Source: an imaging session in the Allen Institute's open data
# Running, stopping and starting shape the task signals of four visual areas

Two groups of neurons in this mouse's visual cortex seem at first to follow the logic of its task. One group, concentrated in the anterolateral area, fires when an expected picture fails to appear. The other, in the anteromedial area, fires in two waves after each correct answer, as though marking the decision and then the reward.

The mouse put both readings to the test. About halfway through the hour it largely gave up the task and began to alternate sprints with rests, while the same pictures kept flashing. Movement came apart from reward, and both signals stayed with the movement. The strong cells of the first group fire when the mouse runs in front of a blank screen, and pictures interrupt them. The second group fires at the stops and starts of running, with or without a picture or a reward.

## The circuit and the experiment

Primary visual cortex (V1) receives the eye's signals through the thalamus and passes them to a ring of higher areas. The lateromedial area (LM) is its closest partner. The anterolateral (AL) and anteromedial (AM) areas are usually assigned to a stream concerned with motion and action, and AM borders parietal cortex.

Excitatory neurons in all four areas were imaged together, about 11 times a second, in one five-month-old female expressing the calcium indicator GCaMP6f. Each area was sampled 275–300 µm deep, and V1 and AM also at 175 µm. After removal of 60 duplicates, mostly cells whose signal leaked into a second plane, 578 neurons remained: 185 in V1, 119 in LM, 124 in AL and 150 in AM. Response sizes are given as percentage changes in fluorescence.

The head-fixed mouse stood on a wheel and watched one of eight photographs flash for 250 ms every 750 ms. Licking when the photograph changed earned water, and licking too early postponed the change. The mouse knew these images from 31 earlier sessions, but this was the first time that flashes were ever left out, 167 in all. Five minutes of blank grey screen came before and after the task, and a repeated 30-second film came last.

For 33 minutes the mouse worked well. It ran about 80% of the time, reported 131 of 170 changes (77%) and licked at about 4% of repeats. Then, having earned 0.94 ml of water, it stopped running for three minutes and touched the spout almost continuously. Afterwards it collected only 19 of 91 changes (21%) and ran in sprints of about seven seconds at nearly 40 cm/s. During sprints it touched the spout indiscriminately, perhaps not always with its tongue, so 72 of those changes arrived while it rested. These two periods are called "working" and "after quitting" below.

## Omission cells fire on a blank screen, and images interrupt them

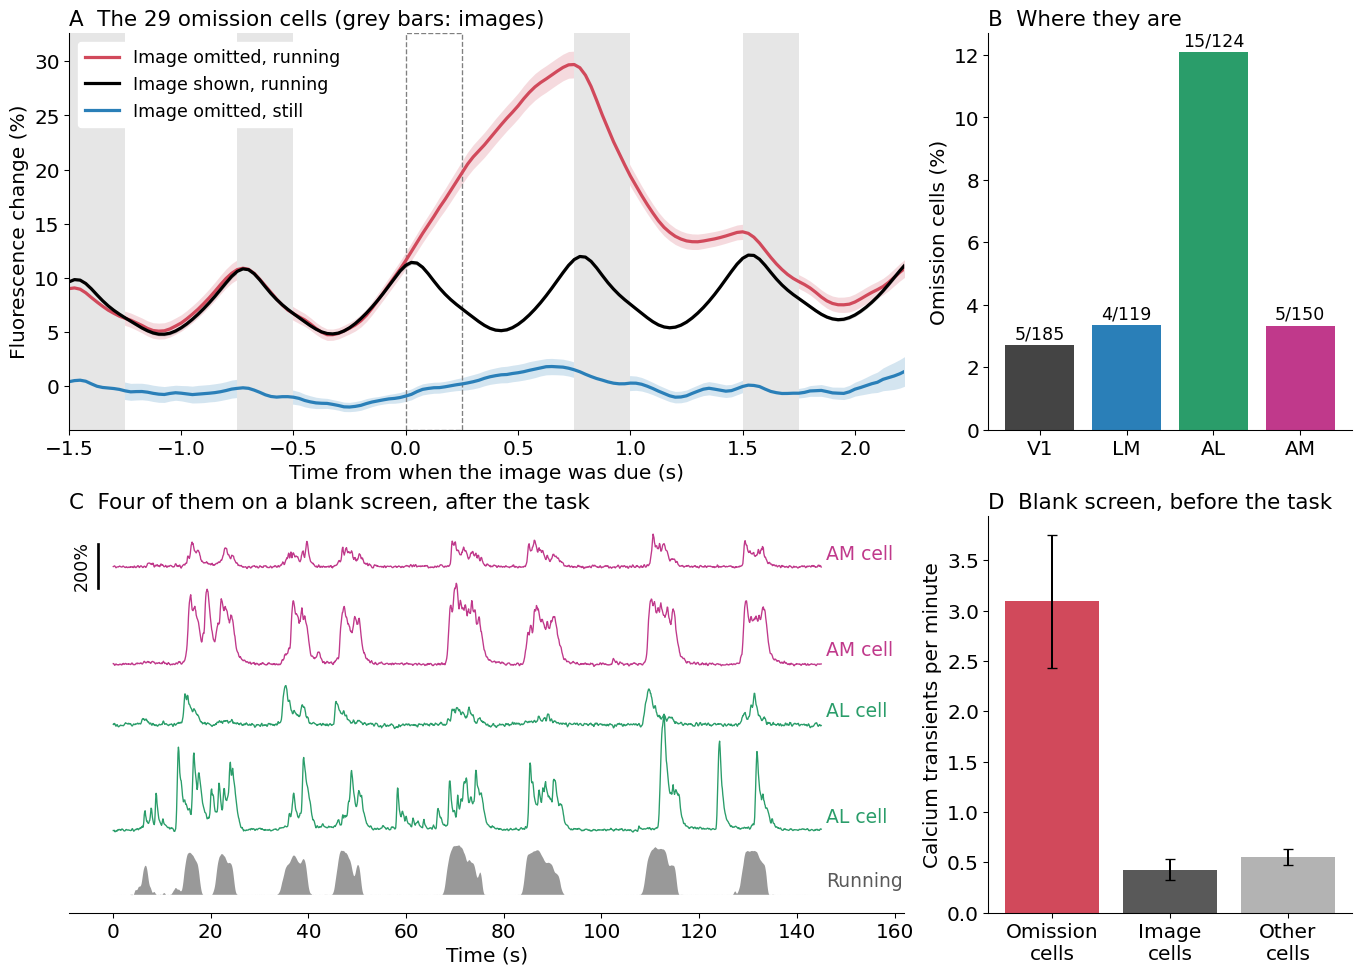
Twenty-nine neurons (5%) became more active when a flash was omitted; no cell passed the same test on ordinary flashes. Fifteen lay in AL, where they made up 12% of cells, against about 3% in each of the other areas (panel B). None lay in the two shallow planes. Ten cells, seven of them in AL, supplied 79% of the group's signal. While the mouse worked and ran, the group averaged 27% late in an omission, against 6% at the same moment after an ordinary flash.

These cells did not wait for the image to go missing. They began to climb in every grey gap, about a quarter of a second after the previous picture disappeared, and the next picture cut them off within about 0.15 s (panel A). Their inferred firing was seven times higher at the end of a normal gap than just after an image. An omission let them keep firing until the following flash. Only one of the 29 was reliably excited by any photograph.

The same cells stood out before the task began. On the opening blank screen, with the mouse running and no rhythm of flashes to violate, they produced 3.1 calcium transients per minute, against 0.5 for other cells (panel D). Nor did the first omissions stand out. The first ten that the mouse ever met while running evoked 15%, and later ones in the working period evoked 28%, a doubling shared by activity in ordinary gaps.

The probable mechanism is release from inhibition: each image recruits inhibition that holds these cells down, and grey lets them recover. Electrode recordings in this task likewise found that visual cortical firing ramps through omissions without a break (Nitzan and Buzsáki, 2025). One result leaves room for more than recovery. Inferred firing during omissions was about three times that on the opening blank screen, although much closer to that during the faster running on the closing one. A rebound, or some expectation, may add to it.

## Strong omission responses depend on running

At rest most of the omission signal disappeared. Eighteen cells identified from the working period alone were followed after the mouse quit. An omission raised their fluorescence by 19 percentage points during sprints (32 omissions) and by 2.5 points during rests (29 omissions). The signal therefore survived the loss of interest in the task, and lost most of its size whenever the wheel stopped. It was similarly weak when the working mouse paused to drink. This dependence belonged to the strong cells. The weaker half of the omission cells gained about 3 points whether the mouse ran or rested.

Running drove the strong cells with no pictures at all (panel C above). On the closing blank screen the 29 averaged 28% during running and 2% during rest, and about two thirds clearly preferred running. Once shared influences such as speed and pupil size were discounted, their fluctuations were almost independent, with a mean correlation of 0.01–0.02. They behave like separate cells under a common drive, with little sign of a self-igniting assembly.

In other work, inhibitory neurons containing the peptide VIP show much of this profile. They are active in locomotion and suppressed by high contrast (Millman and colleagues, 2020), and they ramp during omissions of familiar images (Garrett and colleagues, 2020). Because VIP cells inhibit other inhibitory cells, one guess is that they open a gate for this small set of excitatory neurons. The match is imperfect, since VIP cells were reported to ramp in stationary mice too. A running-related excitatory input may be needed as well.

## AM marks the stops and starts of running

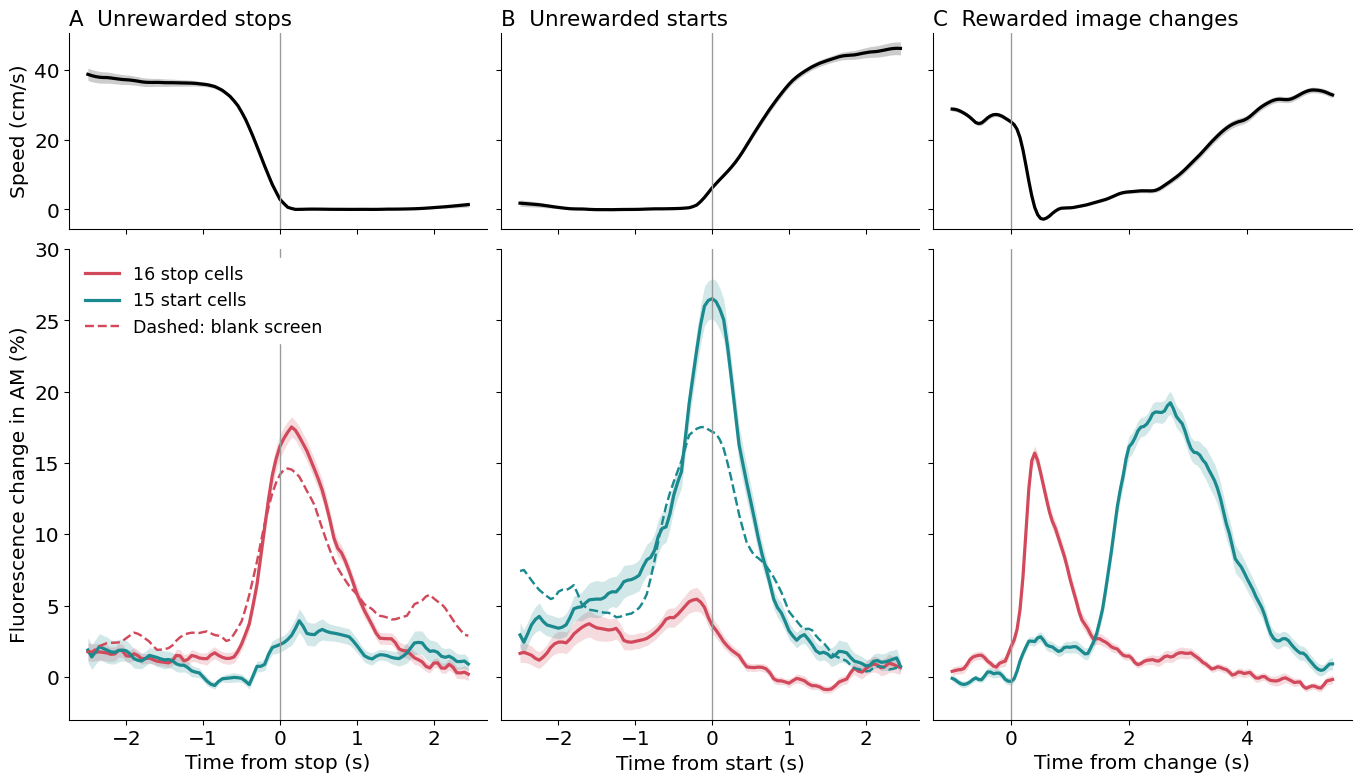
After the mouse quit, it made 69 clean stops and 56 clean starts far from any reward. In AM, 35 of 150 cells (23%) were briefly active at these transitions, exceeding their activity in both the preceding and the following state. No more than 6% of cells in the other areas were, and none was when the transition times were shifted. Inferred spikes, a stricter measure, halved the count in AM but kept its lead. Sixteen AM cells marked stops, 15 marked starts and four marked both. Most of the 35 were not driven by the photographs.

Stop cells rose as the wheel slowed and peaked about 0.2 s after it had nearly halted, gaining 13 percentage points on average (panel A). Start cells gained 16 points and were already rising half a second before the wheel moved (panel B). Individual cells ranged from 1 to 60 points. Both groups did the same on the blank screen, gaining 10 and 9 points, so neither needed a picture.

These cells reproduced the apparent reward sequence. The working mouse answered each detected change by braking, drinking and setting off again. Stop cells peaked 0.4 s after the change and start cells at 2.7 s (panel C), although a single cell supplied about three quarters of that second wave. When a mouse that was already still let a change pass, the stop cells did nothing (63 changes). On ten changes that it answered from a standstill, they gave only a fifth of their usual response.

Licking does not explain them, because responses were equally large at transitions without licks. Stop cells did not need an eye movement either: they also fired at rewarded stops, when the eye moved only a tenth as far as at unrewarded ones. Start cells were less specific. Most starts came with a sideways jump of the eye, and on 19 such jumps with the wheel still, these cells gave nearly half of their start response.

AM probably receives signals about movement or posture from the motor, parietal and retrosplenial regions with which it is connected. The early rise of start cells could be preparation, or it could reflect an orienting movement or shift of body weight that the wheel does not register. The cell that dominated the second wave was most active when the wheel was only creeping. It switched on about 1.8 s after the change, almost regardless of when full running resumed, and may mark the first movements away from drinking.

## Standing still weakened image responses far more than quitting did

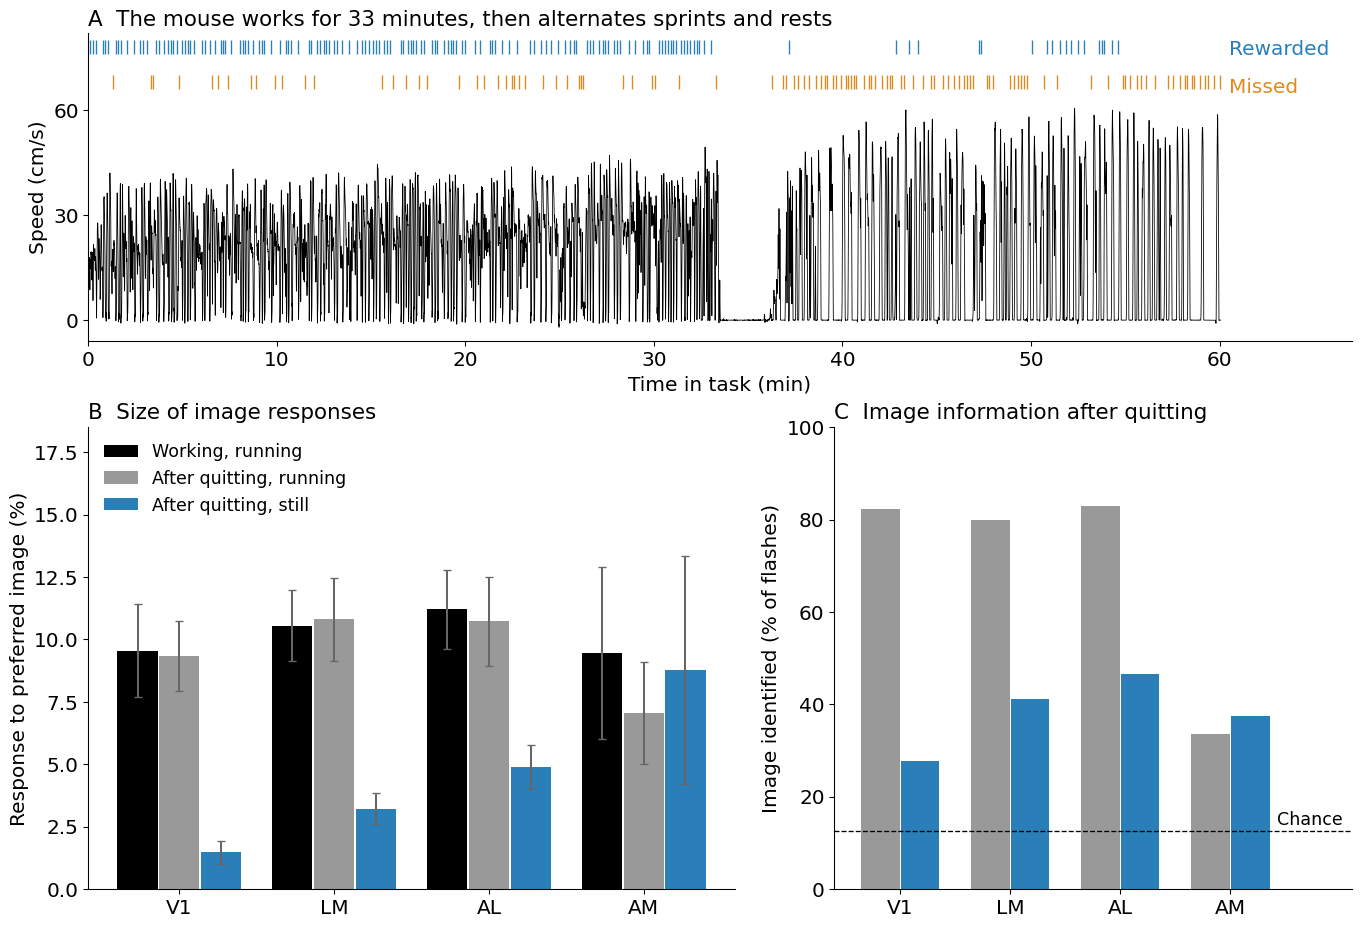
As long as the mouse ran, its cortex represented the pictures about equally well whether or not it was working (panels A and B). Responses to each cell's preferred image after quitting were 98% of their earlier size in V1, 103% in LM and 96% in AL. AM kept 75%, an uncertain decline. A readout of all cells, trained during the working period, still named the image on 99% of running flashes after quitting. That also argues against any serious drift of the recording.

Rest was very different. Responses fell to 16% of their running size in V1, 30% in LM and 46% in AL. AM showed no consistent loss: half of its 24 image-driven cells fell and half rose, and two cells held up its average. V1 cells identified the image on 82% of flashes during sprints but on only 28% during rests, where chance is 12.5%. AM stayed at 34% and 37% (panel C). The gradient held when cells were chosen equally from running and resting trials, and V1 still fell to 21% at matched pupil size.

A sixfold loss in V1 is much more than the roughly twofold effect usually attributed to running, and the eye offers a partial explanation. During these rests the lids narrowed slightly and the eye shifted sideways by about a fifth of a pupil's width, returning for each sprint. On 65 resting flashes with the eye in its running position, V1 kept 32% of its response, LM 59% and AL 63%. The V1 figure is rough, lying anywhere from about a tenth to just over half. During drinking pauses, when the eye hardly moved, all three areas kept about 60%, so the steep gradient belonged to the long rests.

Two things probably combine here. Running raises the gain of visual responses, an effect known to be strong in V1 and weaker or reversed in anterior areas (Christensen and Pillow, 2022). A shift of gaze also slides the photograph across receptive fields, which should matter most in V1, where they are smallest. Yet V1 stayed weak with the eye in place, and no comparable set of V1 cells took over at rest, as a simple shift would predict. The long rests may therefore also be a deeper resting state. This session cannot fully separate gaze from state.

## Cortex signalled the changes that the mouse missed

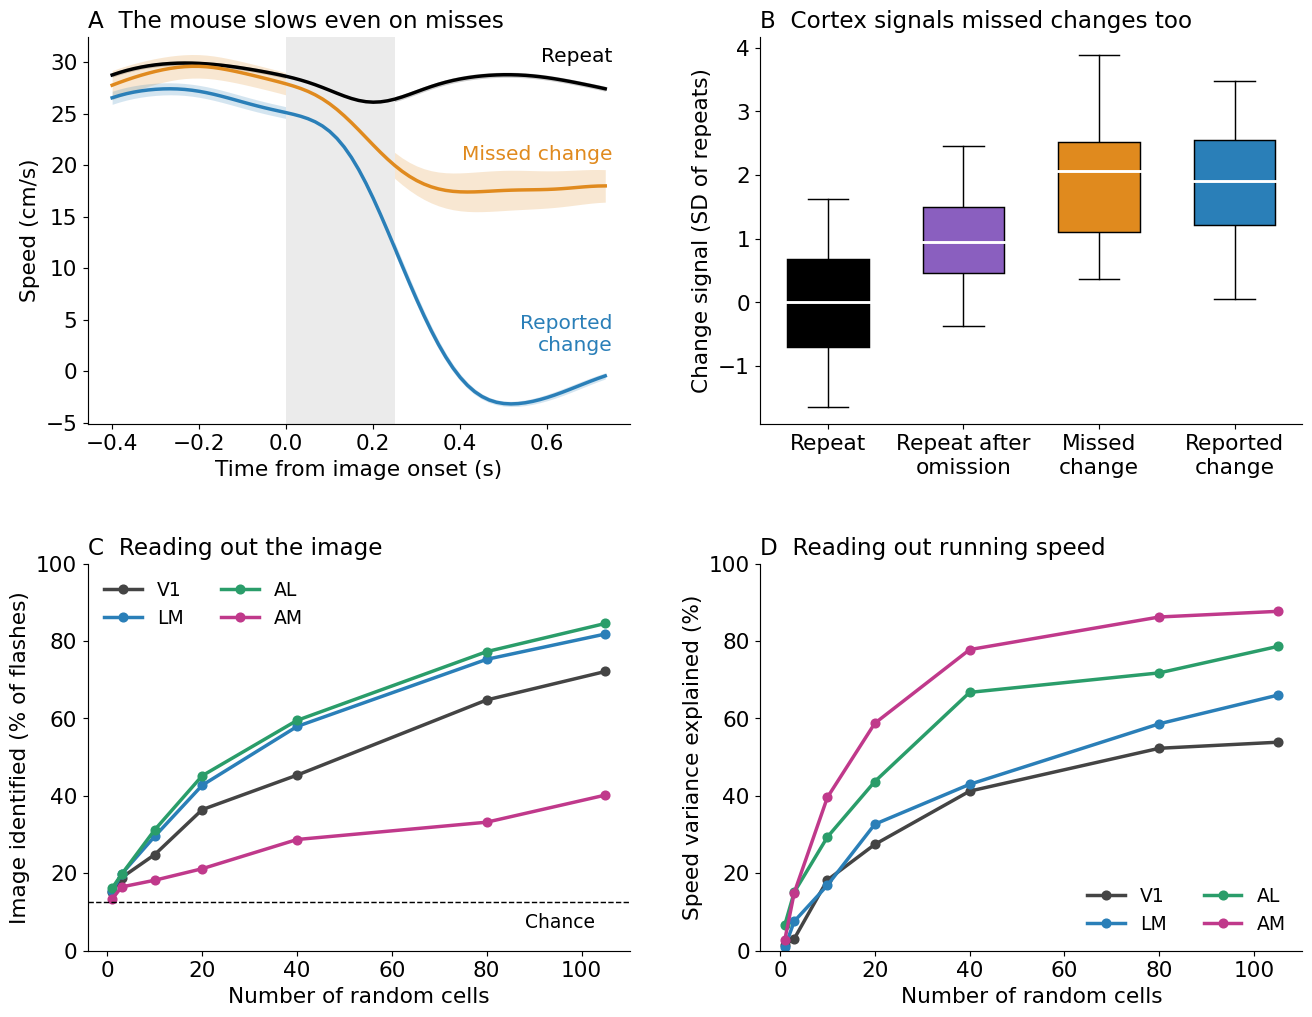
A changed image evoked about twice the response of the same image repeated. In the first quarter of a second the ratio was close to two in all four areas. They diverged only later in the response, giving overall ratios of 1.6 in V1, 1.9 in LM, 2.5 in AL and 2.6 in AM. The working mouse began to brake about 0.15 s after a change, well before its first lick at a median of 0.38 s.

Misses during the working period were mostly not failures of this signal. Within the first quarter of a second, the population told changes from repeats about equally well on reported and missed trials, ranking a change above a repeat 90% of the time in both (panel B). Inferred spikes showed a somewhat smaller boost on misses, 2.5-fold against 3.0-fold, so a weaker signal may contribute. The legs registered missed changes too. On 37 misses the mouse slowed from 29 to 18 cm/s, whereas after repeats its speed recovered fully (panel A). Seven misses were merely late licks, but it slowed on the others as well. Much of the failure probably lay downstream, in committing to a lick.

Omissions produced the opposite error. The unchanged image that followed a gap evoked 1.6 times the usual response and carried about half of a full change signal. The mouse licked at 31% of these images, against 4% of ordinary repeats and 6% of the omissions themselves.

Adaptation probably accounts for both effects. Repetition weakens the pathway that carries one picture, and either a new picture or a longer pause restores the response. A model built on depressing synapses makes the same post-omission mistake (Hu and colleagues, 2021). Consistent with an automatic process, the boost for changes persisted, at 2.5-fold, in the resting mouse after it quit. Whether it explains single decisions is unclear. For post-omission images that drew a lick, the early signal was about 50% larger in inferred spikes than for those that did not, but no larger in fluorescence.

## A few cells carry the picture, and AM carries the speed

Only 186 cells (32%) were reliably excited by a photograph: 35% in V1, 39% in LM, 42% in AL and 16% in AM. Of these, 108 responded to just one of the eight. Image information was correspondingly concentrated. Eight well-chosen cells, one per photograph, identified 85% of held-out flashes in the running mouse. It took about 160 randomly chosen cells to match them.

AM stood apart from the other areas (panels C and D above). Forty random cells identified the image on 45% of flashes in V1, 58% in LM, 59% in AL and only 29% in AM. V1's shortfall came largely from its noisier shallow plane. At the depth sampled in LM and AL, about half of V1 cells were image-driven and forty of them scored 56%.

For running speed the order changed. Across the sprints and rests after quitting, forty cells explained 41% of its variance in V1, 43% in LM, 67% in AL and 78% in AM. While the mouse worked, AM still led with 60%, but AL managed only 27%, against 34% in LM and 15% in V1. A speed readout built from all AM cells during the flashes still tracked the wheel on the blank screen, with a correlation of 0.95.

AL thus carried the picture and distinguished sprints from rests, while this patch of AM mainly described the animal's own movement. The likely cause is a shifting balance between visual and movement-related inputs across the areas. Each area was sampled at one site, though, and the AM cells may have faced an uninformative part of the photographs.

## Many quiet cells were waiting for another stimulus

In all, 254 cells (44%) showed no reliable response to flashes, changes or omissions. The film drove 176 of them, or 115 by a stricter measure based on inferred spikes. Much of the silence during the task therefore probably reflects how little of the visual world eight still photographs cover.

That left 78 cells (13%, or 24% by the stricter measure) that responded to nothing shown. They were alive: 96% produced at least five clear transients. They made up 39% of the shallow cells but only 7% of the deeper ones. Sparser firing near the surface may contribute, but the shallow planes were also dimmer and noisier.

Spontaneous activity bore little resemblance to evoked activity. Image-driven cells dropped from 2.0 transients per minute during the working period to 0.4 on the opening blank screen. Pairs that preferred the same photograph were barely, if at all, more correlated on blank screens than other pairs; the excess was a few thousandths at most, and absent among the most selective cells. The more striking effect of a blank screen was a change in which cells were active, with the image cells quiet and the omission cells firing as the mouse ran.

All of this comes from one session in one mouse that ran a great deal. Inhibitory cells were not recorded and nothing was manipulated, so the mechanisms remain inferences. The session does show that activity locked to an omission or a reward can depend heavily on what the body is doing at that moment.

